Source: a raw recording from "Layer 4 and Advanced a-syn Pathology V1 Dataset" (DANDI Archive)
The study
Alpha-synuclein preformed fibrils, which seed Lewy-like aggregates, were injected into mouse primary visual cortex (V1), and neuronal calcium was imaged there in vivo months later. The file does not say whether this mouse got fibrils or was a control.

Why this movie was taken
It is one of many recordings made to follow activity in layer 4 (3-6 months after injection) and, in other mice, at advanced pathology. This is a visual stimulation run at 3 months (labelled DG, read as drifting gratings); stimulus times are not stored. Two-photon imaging of a live Scnn1a-Cre:GCaMP8s mouse; GCaMP8s, mainly in layer 4 excitatory neurons, brightens when they fire and does not label aggregates. Left: fluorescence, fixed contrast. Right: same field, dF/F against each pixel's 30th percentile in this clip, 0% (black) to +89% (white); falls below baseline are not shown, fine speckle is noise and embossed edges are tissue motion. Raw frames 245-844 of 1500 (10 Hz), 4 averaged per frame: 150 frames, 0.4 s apart, 0 to 59.6 s. Frames rigidly aligned and smoothed. Spatial scale and depth not recorded; the view may be rotated or mirrored. Not chosen for its content; may be uneventful.

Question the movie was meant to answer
Which cells, if any, change in calcium signal during the run, when, and are changes shared or separate?

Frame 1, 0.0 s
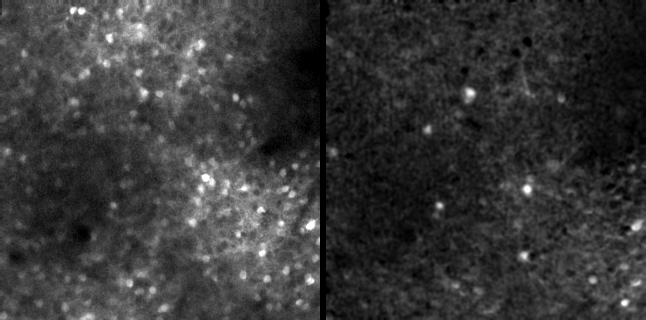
This is a patch of primary visual cortex in a living mouse, where Scnn1a-Cre directs GCaMP8s mainly to layer 4 excitatory neurons. These cells receive visual input from the thalamus, together with local excitation and inhibition, and pass it largely to layer 2/3. When they spike, calcium enters through voltage-gated channels, GCaMP8s brightens, and pumps and buffers then restore rest. In healthy V1, gratings drive different neurons according to their tuning, while arousal and movement can shift many together. The run asks whether that pattern is visible here, in cortex that may or may not carry seeded alpha-synuclein aggregates, which GCaMP8s cannot reveal.

At this moment activity is sparse. Dozens of cell bodies are visible by resting fluorescence, set in two bright patches of labelled neuropil, but only about ten stand clearly above their own baseline, scattered among silent neighbours. A thin process in the upper field is also faintly raised, probably a dendrite or axon. Several of the brightest cells at rest are not raised, so resting brightness, which also reflects expression and focus, does not identify the firing cells. The dark gaps are probably vessels or their shadows, or weakly labelled tissue. Some relief at the right edge looks like tissue motion, so signals there need caution. One frame cannot separate visual responses from spontaneous firing.

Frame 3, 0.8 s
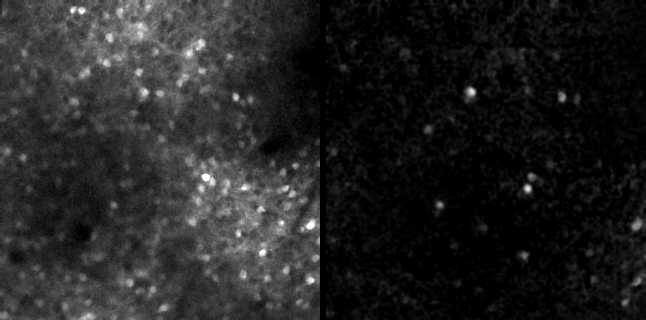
Individual layer 4 neurons are moving in opposite directions, which points to separate firing histories rather than one shared event. Near the dark gap, one cell rises from barely above baseline by 0.4 s and stays raised, joined more weakly by its neighbour at 0.8 s; a cell touching the brightest active soma in the lower patch also climbs. Meanwhile, several cells low in that patch fade, probably because their spiking has slowed or stopped and calcium is being cleared. Two strongly active cells stay high, which with GCaMP8s's fairly fast decay suggests continued firing.

The diffuse signal between the cells also drops, mostly between 0.4 and 0.8 s. Shared activity in dendrites and axons may have subsided, but the relief at the right edge weakens too, so tissue settling into focus could contribute. The thin process noted earlier is gone by 0.4 s, so it too may have reflected movement rather than calcium.

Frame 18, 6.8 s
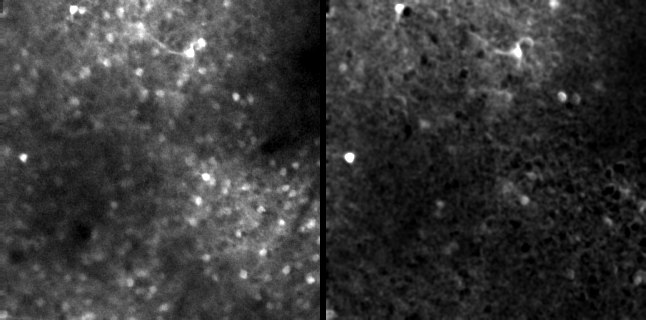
Layer 4 activity passes to different neurons, then a broader rise sets in. The strongest cell between the two patches decays to faint by 4.0 s, as does the brightest active soma in the lower patch, while the cell near the dark gap dips at 1.6 s and recovers, consistent with renewed firing. Two distant, previously quiet neurons then climb: one in the upper patch from about 4.0 s and one beside the dim region from about 4.4 s, both strong by 5.6 s. The upper cell's connected process brightens too, probably a dendrite carrying calcium from back-propagating spikes or synaptic input.

The neuropil quietens around 1.6-2.8 s and is clearly raised by 6.8 s, far more in the upper patch (over 20%) than in the lower (under 10%), so shared input or arousal, if responsible, reaches them unequally. Within the touching pair at the top, one cell flares while its partner stays dark. That partner is at its own baseline and is no dimmer than around 2-3 s, so it is probably a resting neuron seen against brighter neuropil. Most somata rise with the neuropil rather than falling below baseline. Relief in the lower patch shows some movement, but these dark cells do not by themselves show a focus shift.

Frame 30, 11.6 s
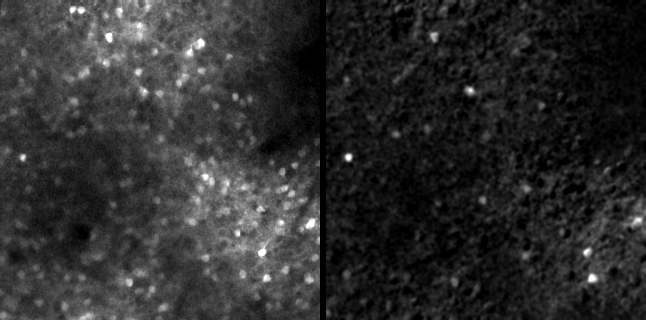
Activity hands over from one sparse set of layer 4 neurons to another, and some of the incoming cells are ones that were active at the start. The upper cell with the bright process is joined by its touching neighbour by 7.6 s; both weaken from about 9 s and are near baseline by 11.6 s. The cell near the dark gap peaks around 8.0-8.8 s. As it falls, another neuron close by flares at 8.8-9.6 s, together with one on the far side of the field, which suggests common drive to a distant pair. The cell beside the dim region outlasts them, suggesting prolonged firing. By 10.8-11.6 s several cells raised at 0.0 s brighten again, including one between the patches, one at the lower patch's inner side and one low in that patch. Similar input or local recurrent connections could have re-engaged part of that set.

Neuropil quietens around the upper cells while staying raised in the lower patch from about 10.4 s, possibly because local input has shifted, though tissue relief at 9.2 and 11.6 s leaves motion as an alternative. In the top pair, the flaring cell stays strong to 10.0 s, and its partner rises about 35-40% above baseline only from 8.8 s, more like its own later firing than recovery of focus. Stimulus tuning and spontaneous firing remain indistinguishable.

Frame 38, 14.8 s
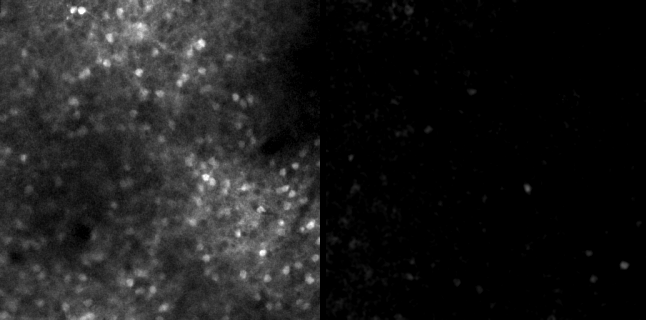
Layer 4 activity around the active lower neurons runs through one more handover, then most of the network quiets. An upper-patch cell fades first, then the cell beside the dim region, while the re-engaged cell between the patches fades only slowly, until about 14 s. The pair low in the lower patch stays strong to about 12.4 s, then declines as a neighbour, already rising at 12.0 s, peaks around 12.4-13.2 s. The inner-edge neuron that was the patch's brightest active soma at 0.0 s climbs again to a peak near 12.8 s, so more of that early set has returned. The peaks are staggered by a second or so, which argues against one synchronous burst but not against a loosely co-active group; the declines over a second or more probably combine calcium clearance with tapering spikes.

Neuropil stays raised around the lower cells until about 13.6 s, even as the tissue relief weakens, which favours local synaptic and dendritic activity over motion alone. By 14.8 s the diffuse signal is below baseline almost everywhere, with only a few dim somata left. Shared input has probably dropped, but such a field-wide fall could also include a focus, blood-absorption or brightness change. No stimulus times mark it as a grating offset.

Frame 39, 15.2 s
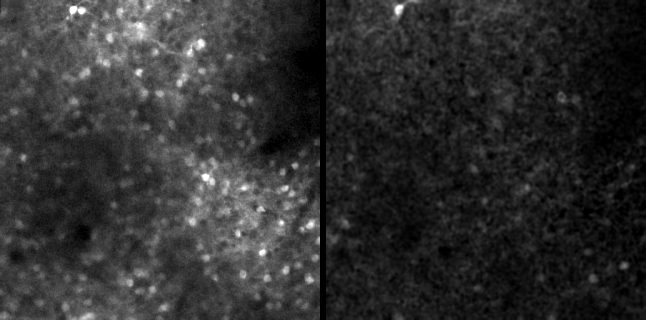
Layer 4 leaves its quiet state abruptly: within 0.4 s the diffuse neuropil signal rises from about 5% below to about 11% above baseline across most of the field, and one neuron flares. That neuron, a member of the bright pair at the top, was barely raised at 14.8 s; it is the same member that was strong from 6.8 to 10.0 s. Thin processes beside it now brighten too, probably dendrites filled with calcium by a burst of spikes. Its touching partner rises little beyond the neuropil, so the strong response is not shared even between neighbours.

The breadth and speed of the neuropil rise would suit shared input, such as a grating onset or arousal. Lower-patch somata rise with it rather than dimming, so a focus shift is not needed to explain it, although fine relief near the lower-right edge shows some movement and a field-wide brightness change cannot be excluded. The flare far exceeds the general rise and is confined to one cell with its processes, so a burst is the likelier reading. Few other somata rise strongly, so a population-wide burst is not shown.

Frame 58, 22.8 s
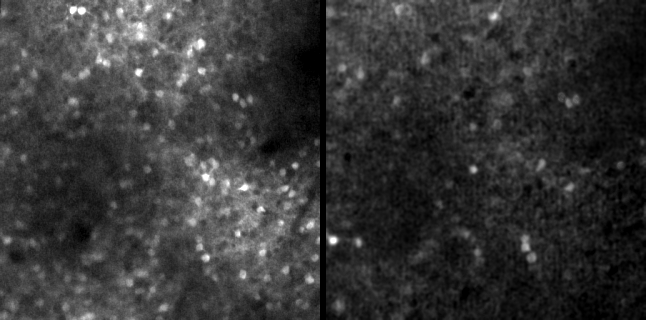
Layer 4 activity continues as long, overlapping responses in separate neurons. The flaring cell of the top pair stays strong through 19.2 s, while tissue relief comes and goes, then weakens by 20.4 s, so repeated firing is likely. Deep in the lower patch, a bright resting neuron flares at 16.0-17.2 s while the neuropil around it is low. The cell near the dark gap, active earlier, starts as a faint ring, as expected for GCaMP in cytoplasm around a darker nucleus. It climbs to a peak near 19.2 s and is back to a ring by 22.8 s, when a close neighbour rises. Later, one cell near the left edge and another in the upper patch become strong, and a short column of lower-patch cells joins by 22.8 s, perhaps through shared input.

Diffuse signal falls by 17.6 s, especially around the lower patch, while the strongest cells stay raised, so their firing does not simply follow the neuropil. It recovers, dips there again at 21.6 s, and is broadly raised at 22.8 s with little relief, favouring shared input, though focus or brightness changes remain possible.

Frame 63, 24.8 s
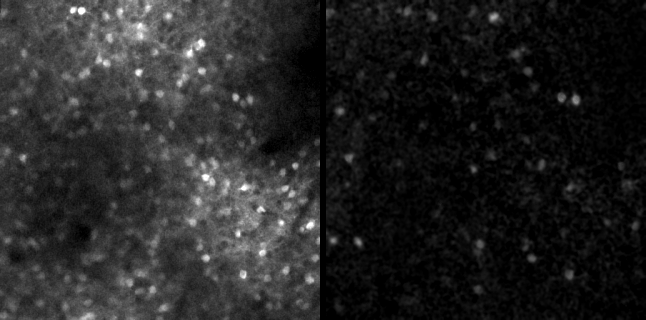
Layer 4 goes through a brief, broad surge and then quiets, while a few neurons keep their own timing. Neuropil jumps to about 24% above baseline by 23.2 s, most in the upper patch, together with a neuron between the patches and both cells of the top pair, and more somata are strongly raised than at any earlier time. By 24.8 s the diffuse signal is back within a few percent of baseline. Shared input or arousal could drive this, but strong tissue relief from 23.2 to 24.0 s means brain movement may inflate it. Quiet somata rise almost as much as the neuropil, so a field-wide change contributes besides the bursts. The neuron between the patches holds its peak to 23.6 s and then decays over about a second, more like calcium clearing after a burst.

Other cells are partly out of step. Near the left edge, one active cell fades as its neighbour climbs to a peak at 23.6-24.0 s; another higher up rises with the surge, peaks at 23.6 s and decays over a second. Near the dark gap, the middle cell of a trio fades while its two flanking neighbours rise to a modest level around 24.0-24.4 s and are still slightly raised at 24.8 s, after the relief has gone. That favours separate timing within the trio.

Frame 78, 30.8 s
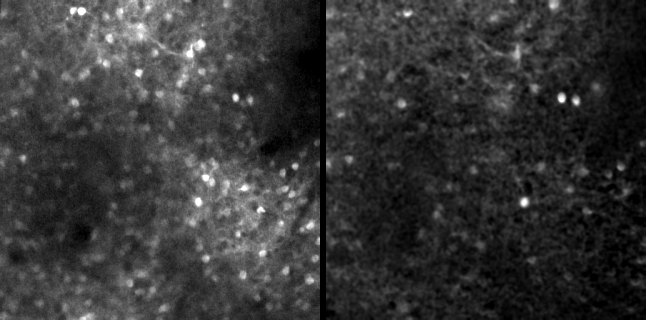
Layer 4 activity moves between local groups while two neighbouring neurons start together and then fire for seconds. The flanking pair near the dark gap fades by 25.6 s and is near baseline at 26.8 s. Both cells rise again in the same 0.4 s step, at 27.6 s. One reaches about 75% by 28.0 s and stays strong, while its partner holds at roughly half that level and gains most at 30.8 s. They probably share input but differ in drive, threshold or tuning. The cell beside the dim region, active earlier, and one in the lower patch flare briefly around 28.8 s. At the patch's inner edge, another neuron goes from faint to intense between 28.8 and 30.8 s, probably by sustained firing.

Neuropil rises in the lower patch at 25.6 s, then in the upper patch at 29.6 s while the lower falls below baseline. These opposite changes argue against uniform brightness drift and suit shifting local input, though tissue tilt could mimic them. The upper cell's process brightens by 29.6 s with little relief, favouring dendritic calcium; returning relief makes the broader rise at 30.8 s less certain.

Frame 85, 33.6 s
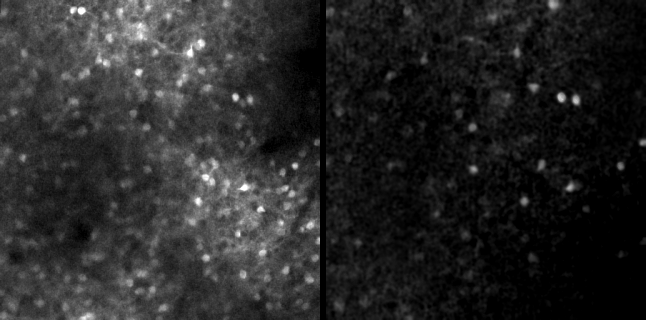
Layer 4 neurons again hand over locally, and the pair near the dark gap separates in time. One of its cells stays strong throughout, while its partner sinks to about half its 30.8 s level by 32.0 s and is strong again by 33.2-33.6 s, probably slowing and then firing anew. That recovery outlasts the tissue relief of 32.8-33.2 s and strengthens the idea of related but separate drive. The intense neuron at the lower patch's inner edge holds to about 31.2 s, then declines over more than three seconds, too slowly for indicator decay alone, so its firing probably tapers. Meanwhile the neuron deeper in that patch that flared at 16 s climbs to a peak around 32.0-32.8 s.

Neuropil falls to about baseline across much of the lower patch by 31.6 s, then brightens locally beside this climbing cell at 32.0 s with little relief, favouring local synaptic or dendritic calcium. The broader rise at 32.8 s coincides with motion and is less certain. The upper cell's process fades after 31.6 s. By 33.6 s the neuropil is quiet again in the lower patch, yet the pair and scattered somata remain raised.

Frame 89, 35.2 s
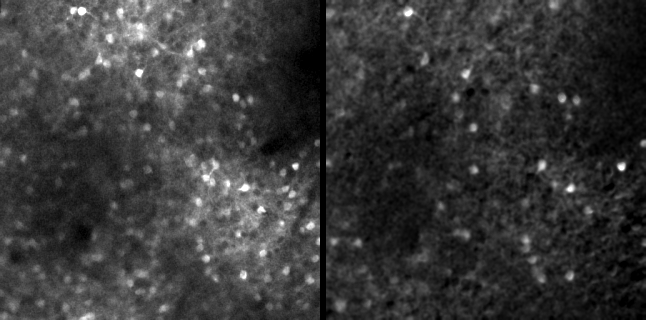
Layer 4 shifts from the pair near the dark gap to cells elsewhere, then enters a broader rise. The pair holds to 34.4 s and weakens together, unlike its recent divergence, while a cell at the lower patch's inner edge also fades. Deeper in that patch, the neuron that peaked at 32-33 s bursts again at 34.4 s with a thin process, probably a dendrite filled with calcium; surrounding neuropil is still low, so its firing does not need a patch-wide surge. A cell where the lower patch meets the dark tissue climbs to 35.2 s, and a column of lower-patch cells that was active at 22.8 s re-emerges from 34.4 s.

Neuropil rises across the lower patch by 34.8 s, before strong relief, favouring shared input. By 35.2 s relief implicates some motion too, while some dark somata may simply be resting cells in brighter neuropil. One of the top pair then flares within 0.4 s beside a bright process. This is the partner that did not follow at 15.2 s, and the cell that flared then now stays at rest. The two touching neurons therefore respond separately, on different occasions, as differently tuned or differently driven neighbours would.

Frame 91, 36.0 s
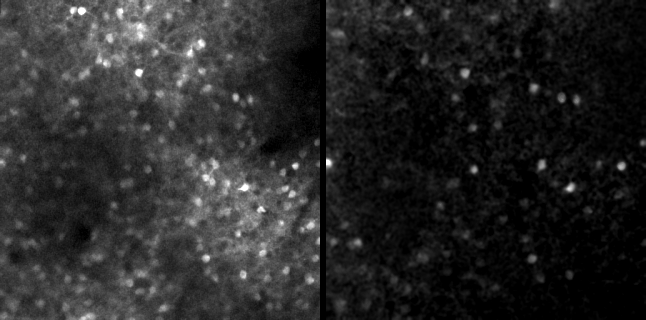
Layer 4's broad rise subsides within 0.8 s, but a scattered set of neurons stays active. Neuropil falls first in the lower patch, to near baseline by 35.6-36.0 s, while the upper and left parts of the field remain roughly 5-10% above baseline; shared synaptic drive has probably dropped. Tissue relief fades with it, so the brain settling back could exaggerate the fall.

The flaring cell of the top pair falls from about 70% to 40% above baseline by 36.0 s, still clearly raised while its partner rests, consistent with a burst followed by weaker firing rather than a momentary focus shift. The upper cell below it, the cell where the lower patch meets the dark tissue, the deep lower-patch neuron and the pair near the dark gap also remain raised, while a neuron between the patches brightens slightly. A cell at the left edge becomes strong by 35.6 s and stays so. Its rise against falling neuropil favours its own firing, though its position at the border makes motion a concern.

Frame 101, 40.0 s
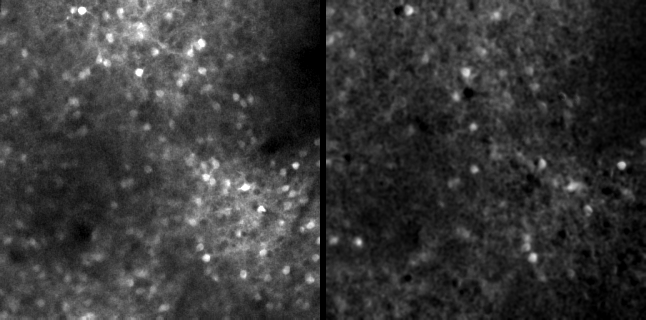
Layer 4 drops into a quiet state, then recovers broadly, while one neuron fires strongly against the fall. By 36.8 s the neuropil is at or below baseline almost everywhere, yet the deep lower-patch neuron that burst at 32-35 s intensifies again with a thin process, probably a dendrite filled with calcium. It stays intense to 37.6 s and weakens over the next 1-2 s, as expected when firing tapers and calcium is cleared; it never returned to rest between bursts. The left-edge cell fades by 36.8 s and the pair near the dark gap by about 38 s.

Neuropil returns first in the upper patch at 37.6-38.4 s and is widespread by 38.8 s. A neuron low in the lower patch climbs to a peak near 39.2 s, and a distant lower-left cell strengthens too. Shared input could drive this recovery, but relief shows that the tissue has moved. In the top pair, the cell that flared at 35.2 s strengthens again to 40.0 s while its partner stays at rest and looks dark against the raised neuropil. At 6.8 s the roles were reversed, which suits two separately driven neurons better than a repeated focus shift.

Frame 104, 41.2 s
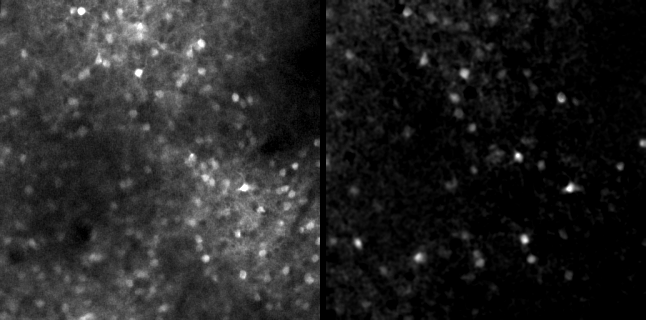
Layer 4's broad signal collapses while several neurons begin or strengthen their responses, some of them together. Neuropil falls progressively from 40.4 s and by 41.2 s is slightly below baseline in the lower patch and only faintly raised above it elsewhere. Shared synaptic drive has probably dropped, but tissue relief at 40.4 s and its later fading mean the brain settling back may contribute. The resting cell of the top pair stays dim; it is less conspicuous only because the surrounding neuropil has fallen.

Against this fall, a neuron at the lower patch's inner edge goes from faint to intense between 40.4 and 40.8 s with a short process, probably a burst filling its proximal dendrite with calcium. Two other cells, one low in the lower patch and one far across the field, rise sharply in the same 0.4 s step and decay alongside it, so these scattered neurons probably share drive. The deep lower-patch neuron strengthens again, and a neighbour of the low cell fades. The cell near the dark gap follows later, from a faint ring at 40.8 s to clearly raised at 41.2 s. Common onset in some cells and delay in others fit neither one population burst nor wholly independent firing.

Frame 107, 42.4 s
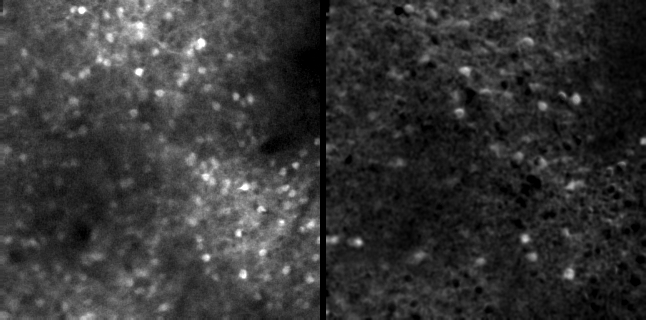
Layer 4 passes activity between close neighbours as a new broad rise builds. The cell near the dark gap is already fading at 41.6 s, when a neuron beside it appears; that neuron, which also followed it at 8.8 s, peaks at 42.0 s and then weakens. On the first cell's other side, its frequent partner becomes strong only at 42.4 s. Such staggered peaks suggest separate firing, though the last coincides with tissue relief. The inner-edge neuron and the deep lower-patch neuron dim progressively over a second or more, consistent with calcium clearance as their firing tapers.

Neuropil recovers first among the upper cells at 41.6 s and spreads into the lower patch by 42.0 s, before the strongest relief, so shared synaptic input or arousal probably contributes. By 42.4 s many somata have crescent edges and about a quarter of those in the lower patch fall clearly below the surrounding neuropil, more than in earlier broad rises, so here movement with some change of focus is likely. A neuron low in the lower patch also flares then, but its compact, filled soma makes a burst plausible.

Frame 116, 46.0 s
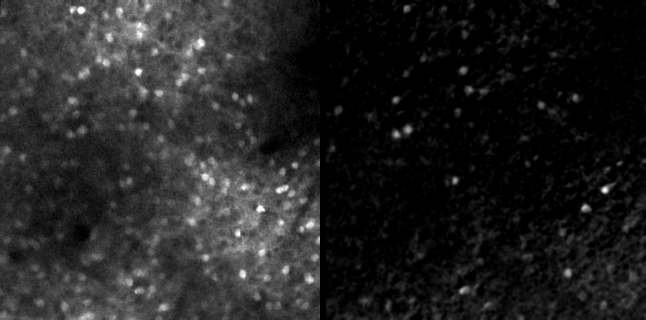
Layer 4 quiets, then recruits one of its largest sets of active neurons, then quiets again. Neuropil drops by 43.2 s while tissue relief is strong and nearly half of the lower-patch somata look dark, a probable focus change. Yet the neuron low in the lower patch stays intense to 44.0 s, outlasting the disturbance and supporting a real burst.

Diffuse signal returns by 43.6 s and is widespread at 44.0 s with little relief, favouring shared synaptic input or arousal. Several separated neurons become strong within 43.6-44.0 s, one between the patches amid a local neuropil glow and one on the lower patch's outer side. At 44.4 s two upper-left neighbours flare together, along with the neuron near the dark gap that had fired with one of them at 8.8 s. About ten scattered neurons stand well above their surroundings by then, against about four in a typical frame, so many cells probably receive common drive, although each group has its own onset. An upper-left cell that rose at 43.6 s is already fading.

Dark somata and relief return at 44.8 s and make small rises there suspect, but the pair declines smoothly over a second or two, probably through calcium clearance. By 46.0 s neuropil is near or below baseline except in the outer lower patch, where one more neuron has appeared at 45.6 s.

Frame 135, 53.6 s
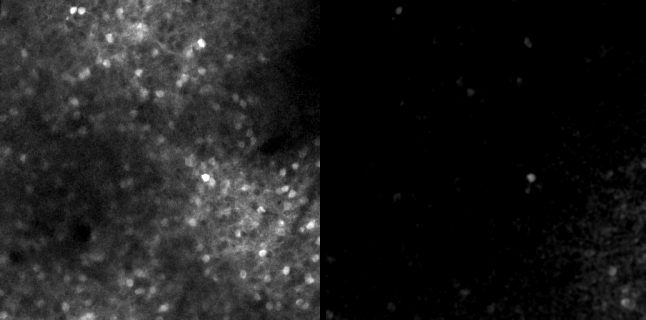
Layer 4 sinks into its longest quiet state so far, then re-engages through only a few neurons. The upper-left pair and the outer lower-patch neuron with its process are much fainter by 47.2 s. By 49.6 s almost no cell stands above baseline, and the neuropil is dark throughout, reaching its lowest level, about 13% below baseline, at 50.0-50.4 s. Local firing and synaptic drive have probably both fallen, though a focus or blood-absorption change could deepen the drop. It could be a gap between gratings or lower arousal, but without stimulus times this stays open.

At 50.8-51.2 s a neuron at the lower patch's inner edge, its brightest soma at rest, becomes raised together with one of the top pair. The lower cell strengthens to 52.8 s and is still clearly raised at 53.6 s, suggesting sustained firing. The top cell, the member that flared at 15.2 s, peaks near 52.0 s and is faint by 53.6 s. Its partner neither follows nor darkens, and tissue relief is slight, so a burst is likelier than a focus shift. The near-common start followed by different decays suits shared drive with cell-specific responses. Two cells low in the lower patch join by 52.4 s. Neuropil returns modestly, then persists only in the outer lower patch, which suits local input, although tissue tilt could mimic it.

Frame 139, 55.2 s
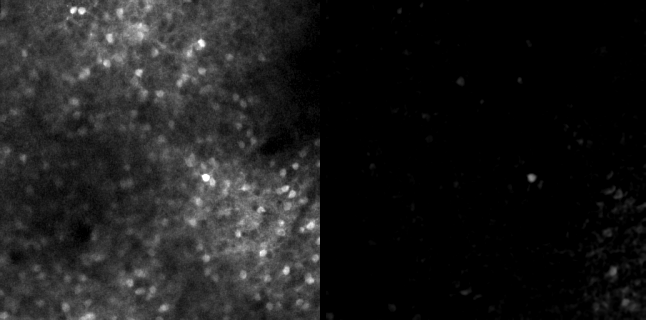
Layer 4 stays largely quiet while one neuron keeps firing through it. The neuron at the lower patch's inner edge dips slightly at 54.0 s, is strong again by 54.4 s and holds to 55.2 s, about 4 s after it was first seen raised. GCaMP8s decays too fast for one early burst to explain this, so repeated spikes probably keep renewing its calcium. A cell low in the outer patch also stays raised, more weakly, as the neuropil around it falls. Neither cell simply follows the diffuse signal.

That neuropil fades in the outer lower patch by 54.4 s, when a weak glow appears in the upper patch and is mostly gone by 54.8 s. Local input could be moving between regions, but this brief, faint alternation also fits tissue tilt. By 55.2 s crescent-edged somata in the outer lower patch point to motion, so the signal returning there is not good evidence of new firing.

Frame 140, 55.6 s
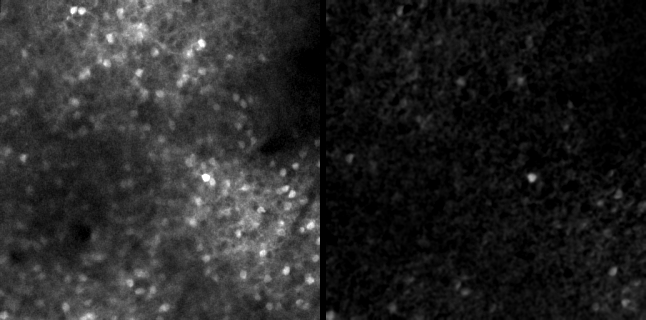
Layer 4 begins to lift out of its quiet state, but weakly and without a population burst. Within 0.4 s the diffuse signal goes from at or below baseline across most of the field to slightly above it, while the crescent-edged relief in the outer lower patch largely disappears. Less motion as the signal rises favours a small shared increase in synaptic and dendritic calcium, perhaps from thalamic input or arousal. The rise is faint and speckled, however, and reaches even weakly labelled tissue, so a field-wide brightness or focus change remains possible.

Few neurons join clearly. One near the left edge goes from barely detectable to modestly raised, and an upper-patch cell strengthens slightly. The inner-edge neuron stays strong, as before the diffuse rise, so its continued firing probably reflects its own drive. As the relief clears, a few weakly raised somata remain in the outer lower patch, so motion did not produce all of the signal there.

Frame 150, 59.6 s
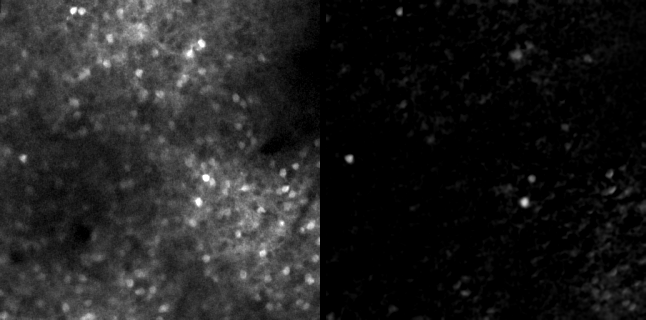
Layer 4 returns to quiet, then re-engages through a few separated neurons. The faint rise at 55.6 s is largely gone by 56.0 s, so it did not lead into a sustained response. At 57.6 s neuropil rises in the outer lower patch as the inner-edge neuron dims, which may reflect local input, a small tissue tilt, or both.

At 58.4 s four cells rise in the same 0.4 s step: the left-edge cell, the member of the top pair that flared at 15.2 and 52.0 s, and two neighbours at the lower patch's inner edge. A common start among distant cells probably reflects shared drive. They then diverge: the upper neighbour, the patch's brightest resting soma, weakens, while the lower, last strong around 31 s, gains strength beside a local neuropil glow and holds; the top cell falls to less than half its peak by 59.6 s. This favours cell-specific responses to that drive over a shared brightness change.

Diffuse signal moves to the upper patch at 58.4-58.8 s, then weakens, though tissue tilt could explain this. Crescent-edged relief makes the outer patch unreliable by 59.6 s.

